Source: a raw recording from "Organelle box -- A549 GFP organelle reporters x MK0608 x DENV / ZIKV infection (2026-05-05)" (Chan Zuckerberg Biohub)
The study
Live human A549 lung adenocarcinoma cells carrying one GFP organelle marker and one mCherry virus reporter are imaged in 3D every 6 h, with or without dengue or Zika virus, and with the antiviral MK-0608 (blocks viral genome replication) or its solvent DMSO.

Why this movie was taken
It is one field of well E4 (Zika virus plus DMSO), one of 15 filmed there; uninfected wells with DMSO (E2) or 30 µM MK-0608 (E3) share the marker and display settings. Nobody chose it for what it shows. Top left: GFP-SEC61B, marking endoplasmic reticulum (maximum projection, perhaps not the full cell depth). Top right: label-free phase, one plane. Bottom left: mCherry pAL17, a Zika translocation sensor; from general knowledge, such sensors are anchored in the ER and enter the nucleus once the viral protease cuts them. Bottom right: merge, GFP green, mCherry magenta. Four frames, at 0, 6, 12 and 18 h after the first; filming began a few hours after virus was added, dose not given. 0.353 µm per pixel; gamma 0.7, brightest parts can saturate; no bleaching, drift or focus correction. Cells can move, divide or detach unseen between frames.

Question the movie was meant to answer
In a well given Zika virus without antiviral, do the ER marker, the sensor's location and the cells' appearance change over 18 h, and in which cells?

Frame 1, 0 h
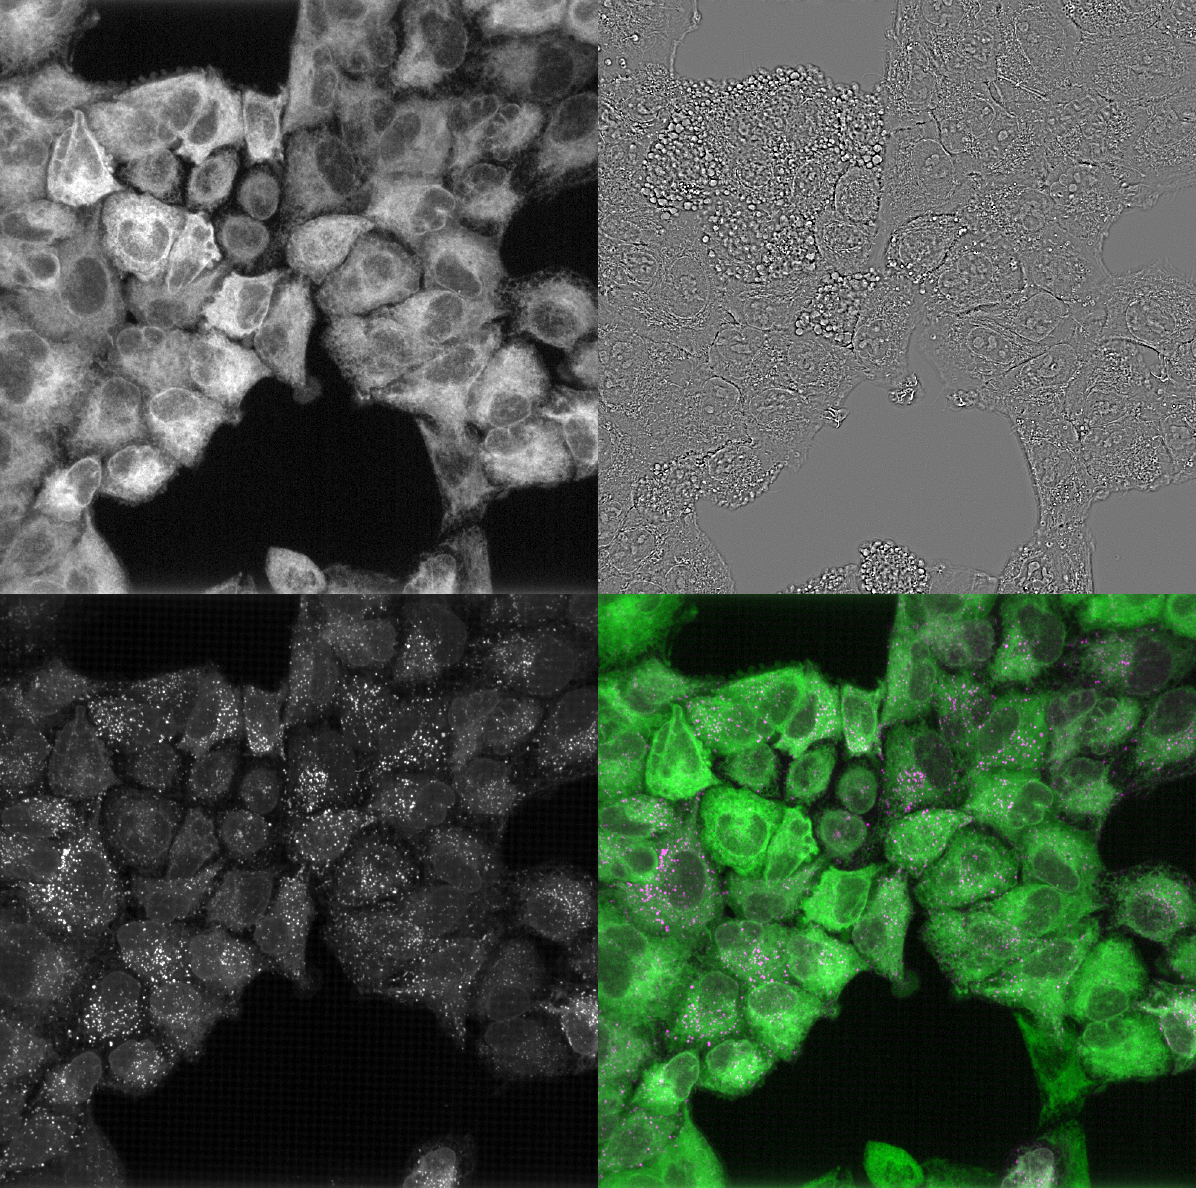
Zika virus depends on the organelle labelled here. In other work, its RNA is translated on the ER, its polyprotein is threaded through the membrane by the SEC61 translocon, and its NS2B-NS3 protease cuts the products free. Replication compartments then form as invaginations of the ER membrane. GFP-SEC61B therefore reports the membrane the virus would remodel, and the pAL17 sensor should send mCherry into nuclei once that protease is active. With only DMSO present, genome replication is not drug-blocked.

The A549 cells form spread, touching islands around bare gaps. In most, the ER is a fine cytoplasmic mesh continuous with the nuclear envelope, with no clear perinuclear mass, although marker level differs widely between neighbours. A few nuclei are already notched or many-lobed, as some are in uninfected wells, so that shape alone is not a viral sign. In most cells, the sensor lies in a faint ER-like haze and bright cytoplasmic puncta, possibly endolysosomes or aggregates, while nuclei stay dim. This gives no clear sign of widespread protease activity. A cell at the lower edge has stronger diffuse mCherry over its nucleus, but overlying cytoplasm could explain that in a projection.

A patch of cells near the upper gap and a few others are packed with refractile globules in phase, several with bright SEC61B. These could be vacuoles, lipid droplets or surface blebs. Uninfected wells contain similar cells at this time, so the globules need not be viral; they are a baseline for later damage.

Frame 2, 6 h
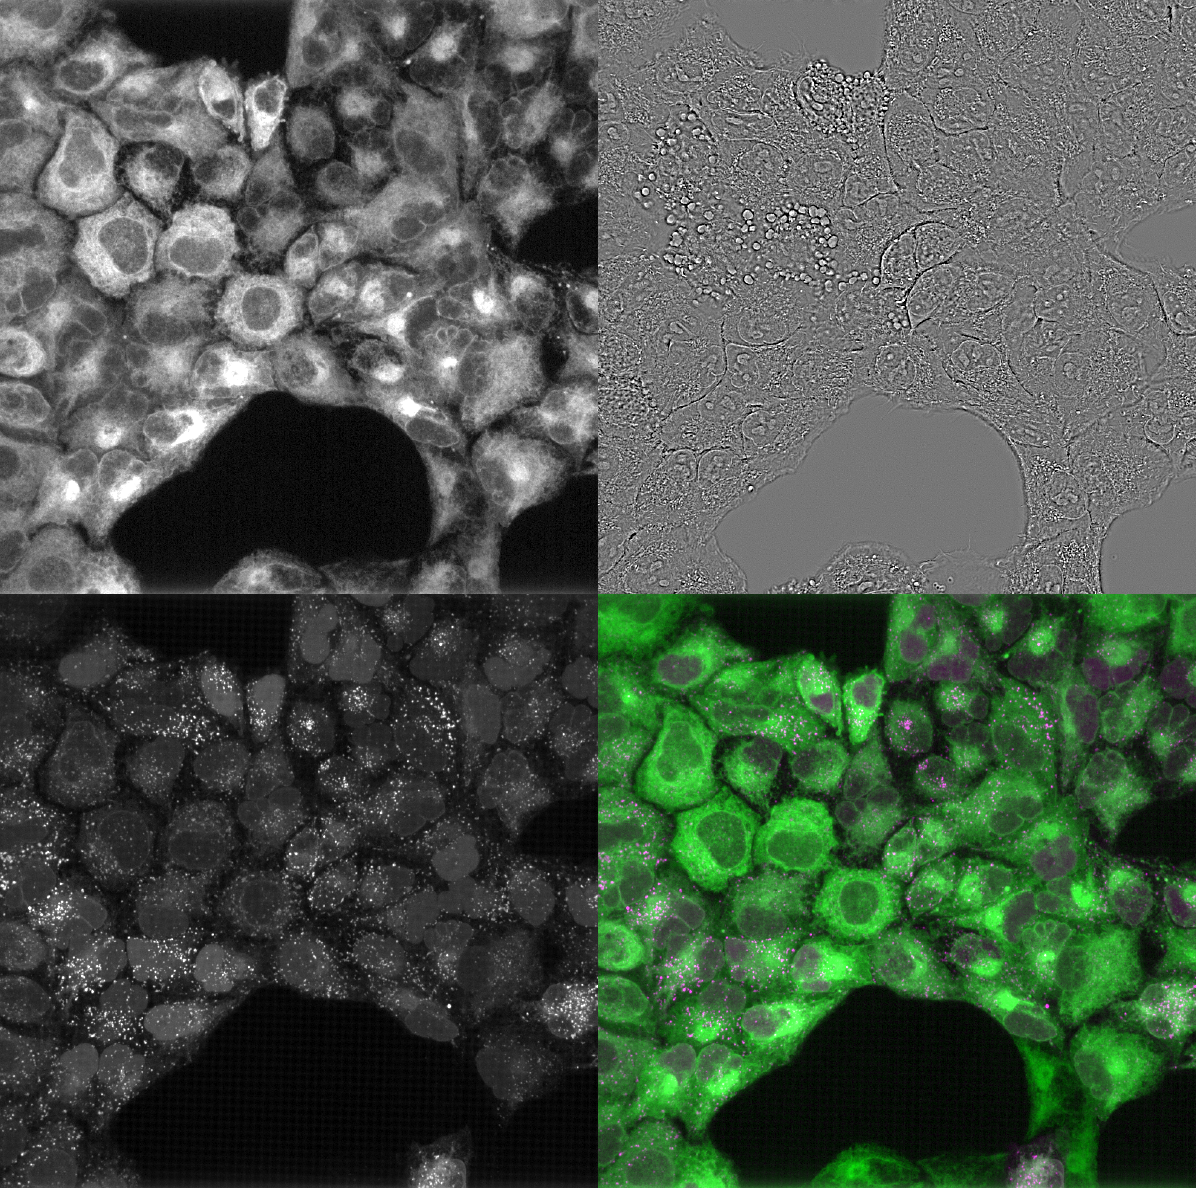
Zika protease now appears active in many cells, and their ER is being reorganised. mCherry fills nuclei that were dim at 0 h, standing above the surrounding cytoplasm in cells along the upper and lower gaps and on the right; these nuclei are about twice or more as bright as those of mesh-ER neighbours, as expected if NS2B-NS3 has cut the sensor from the ER. Many of the same cells have gathered SEC61B into a compact mass beside the nucleus, often with the nucleus indented against it. In other work, Zika virus concentrates ER into perinuclear compartments rich in viral proteins and double-stranded RNA (PMC10754076), so these are probably viral factories, though SEC61B alone cannot show replication.

The response is uneven: several bright cells left of centre keep a mesh ER around a smooth nucleus with little mCherry, so they are probably uninfected or at an earlier stage. Cytoplasmic puncta persist. They are sparser in these mesh-ER cells, but that was already so in the bright globule-bearing cells at 0 h, so puncta alone say little about protease.

The refractile patch has thinned and spread cells now occupy much of it. The remaining globules lie partly over mesh-ER cells, so they neither mark imminent death nor follow the viral response. The sheet remains attached and has closed the central cleft.

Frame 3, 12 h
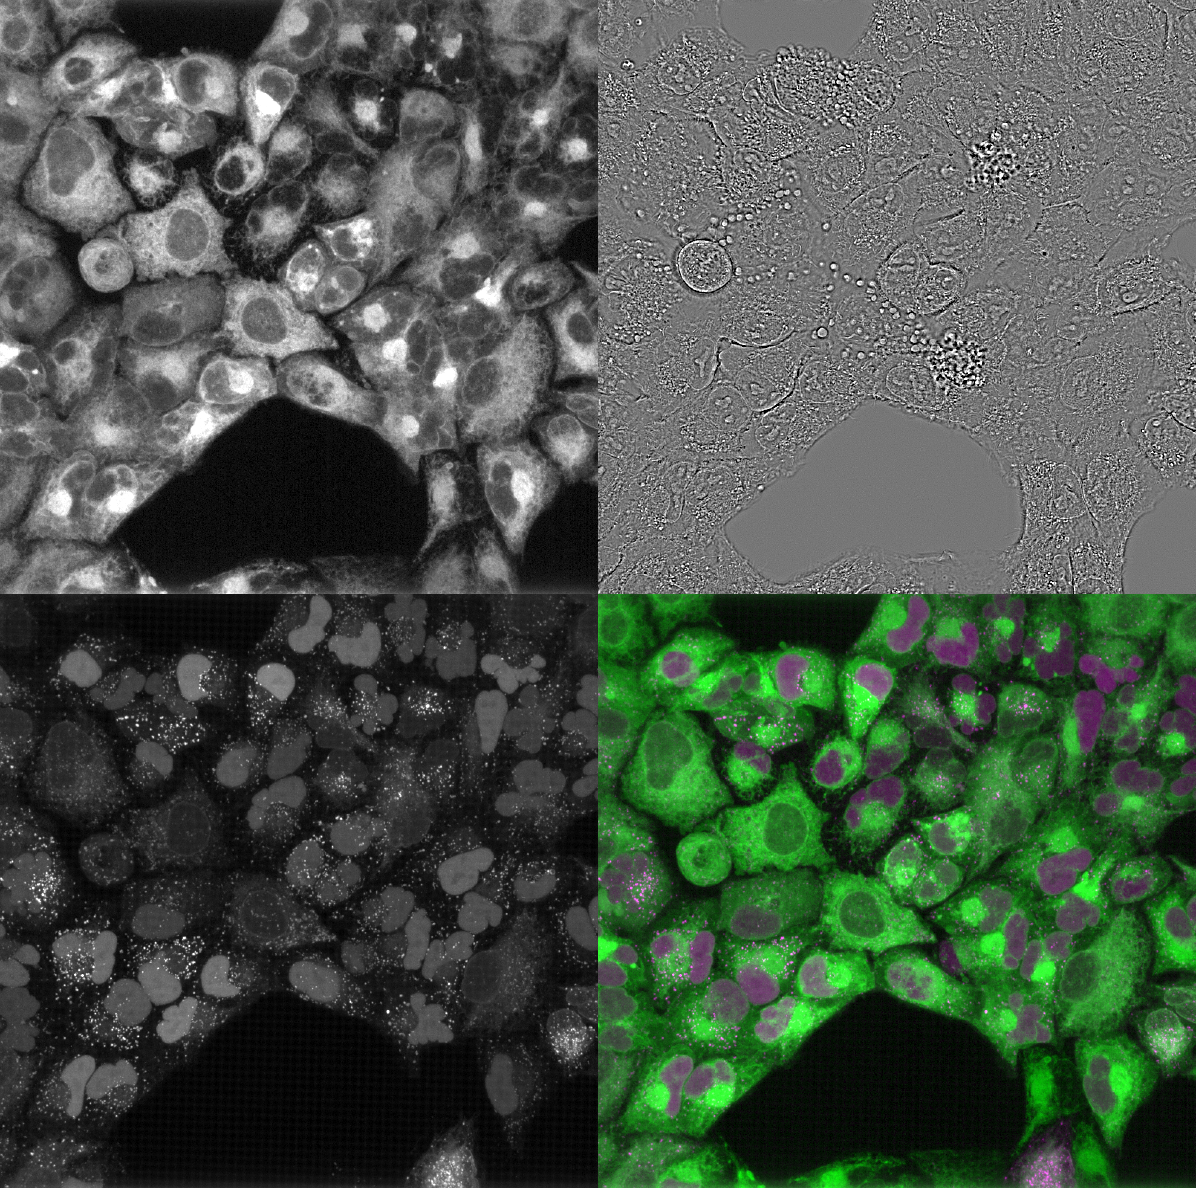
Zika protease activity appears to have spread and built up between 6 and 12 h. Cleaved sensor now fills most nuclei well above their cytoplasm. In the strongest cells, such as those at the upper gap, the cytoplasmic haze has faded as the nucleus brightened, so sensor seems to be leaving the ER pool rather than merely being made in larger amounts. Mesh-ER neighbours keep both haze and dim nuclei, which argues against a field-wide brightness change. Puncta have also thinned.

The ER response has matured too: SEC61B masses are denser and sharper, and many nuclei beside them are kidney-shaped. In other Zika-infected cells, the nucleus is likewise distorted into a bean shape against the ER-derived compartment (PMC8699624), so the mass probably moulds it, perhaps with the cytoskeleton. Many-lobed nuclei are common here, but their cause is less clear. A cell between the lower and right-hand gaps had a mass at 6 h while its nucleus was as dim as mesh-ER nuclei, and its nucleus has since brightened about twofold, so ER clustering need not wait for a strong sensor signal.

A minority still resists or lags: two cells left of centre and large cells at the left and right keep a mesh ER and smooth, dim nuclei. One cell beside them has rounded up with little nuclear mCherry; it could be entering mitosis or detaching. Two new coarse granular clusters in phase may be dying cells or debris, but most cells remain spread and attached, so infection is still largely non-lytic here.

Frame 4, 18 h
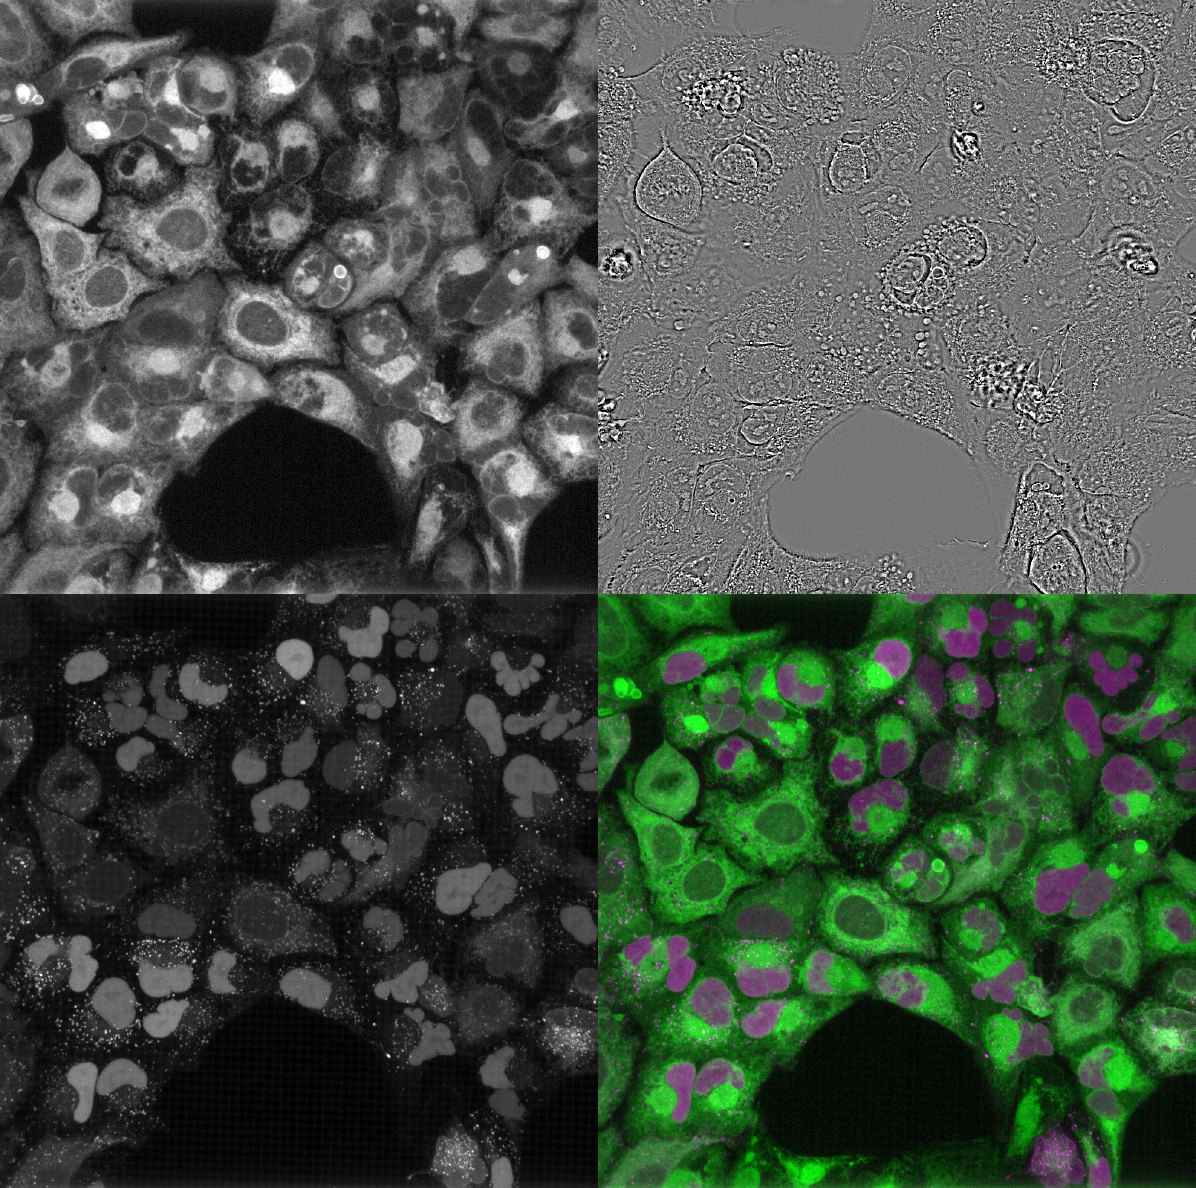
Cells without strong protease activity are apparently still cycling, while responding neighbours stay in the remodelled state. The rounded cell left of centre is gone, and two smaller mesh-ER cells with dim nuclei lie in its place. They are probably its daughters, which favours mitosis over detachment. The large mesh-ER cell above them has apparently drawn up into a teardrop with a central band excluding SEC61B, probably a metaphase plate. On the right, two smaller mesh-ER cells with dim nuclei occupy the place of the single large one, so it may have divided too. Two other mesh-ER cells near the centre still have smooth, dim nuclei after 18 h, so they are uninfected, restrictive or very delayed.

Responding cells keep dense SEC61B masses, indented or lobed nuclei and strong nuclear mCherry. Nuclei that could be followed rose only about a tenth since 12 h, so accumulation is slowing. The cytoplasmic sensor continues to thin, so substrate may be running down. SEC61B outside the masses has dimmed as well, more than in uninfected wells, as if ER were being gathered from the periphery or marker lost.

Damage is growing locally: compact refractile bodies, some with bright SEC61B fragments, are probably dying cells or debris. The central cluster has swollen, vacuole-like compartments, and similar clear crescents lie beside nuclei in a few cells elsewhere. Yet most responding cells remain attached and the lower gap has narrowed, so lysis is still limited.

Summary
Zika virus builds its replication sites from ER membrane (known from other work). Here, ER reorganisation accompanies release of the sensor into nuclei, the expected sign of NS2B-NS3 protease activity. At 0 h, most A549 cells had a mesh-like ER and dim nuclei, with mCherry in cytoplasmic puncta and a faint haze. By 6 h, many cells had gathered SEC61B into a mass beside the nucleus, and nuclear mCherry was rising in a subset, to about twice the mesh-ER level or more. By 12 h, most nuclei were filled with sensor, the masses were denser, and many adjoining nuclei were kidney-shaped. By 18 h this state persisted, with nuclear signal rising only about a tenth further. Meanwhile the cytoplasmic sensor drained away: typical mCherry over the cell area fell by about 40% in 18 h and puncta roughly halved, while SEC61B outside the masses dimmed. A minority kept mesh ER and smooth, dim nuclei; some apparently kept dividing. The refractile globules of 0 h, also present in uninfected wells, mostly dispersed without widespread loss of cells. Coarse granular clusters at 12 h and compact refractile bodies at 18 h suggest later, local death, while most cells stayed attached.

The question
Within this field, yes: ER marker, sensor location and cell appearance all change, the first two in most cells. SEC61B masses and the first nuclear mCherry appear at 6 h; both are widespread at 12 and 18 h. The two changes largely coincide cell by cell, while mesh-ER cells retain dim nuclei, so a uniform imaging change is unlikely. Phase changes are weaker and local, clearest at 18 h. Three uninfected fields, two with DMSO and one with MK-0608, kept a mesh ER and dim nuclei through 18 h, and another field of this Zika well showed the same masses and nuclear signal. This supports attribution to Zika virus, although each condition is a single well, infection was not independently stained, and no infected well with MK-0608 was compared. Many-lobed nuclei and globules occur in uninfected wells too, so they are not specific. The 6 h gaps hide order, divisions and deaths. Dim nuclei can also reflect low sensor expression: a cell near the lower edge has a SEC61B mass but almost no mCherry.

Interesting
1. Mesh-ER cells apparently divide beside responding ones: a cell rounded at 12 h is replaced by two at 18 h, a neighbour shows a probable metaphase plate, and a large cell on the right may also have become two. They may have escaped infection or restrict it. Division is fairly likely, resistance uncertain. Test by imaging every 15 min, then staining viral RNA, NS3 and interferon-response proteins in the same cells.

2. Nuclei become kidney-shaped against SEC61B masses, as reported for other Zika-infected cells (PMC8699624). The association is clear; the cause is not. Many-lobed nuclei are harder to read, because some exist at 0 h and in uninfected wells; they may be micronuclei after failed mitosis. Test with DNA, lamin, tubulin and dsRNA labelling, and by depolymerising microtubules after infection: in that work the mass still formed without them, so mass and microtubule effects on the nucleus could be separated.

3. The central cluster at 18 h contains swollen compartments, one ringed by bright SEC61B, and a few other cells show clear crescents beside the nucleus. ER-derived vacuolation resembling the paraptosis-like death reported for Zika (reviewed in PMC6971992) is possible, but engulfed debris or retracting cell edges could look similar; confidence is low. Test with correlative electron microscopy, a luminal ER marker and a membrane-integrity dye.

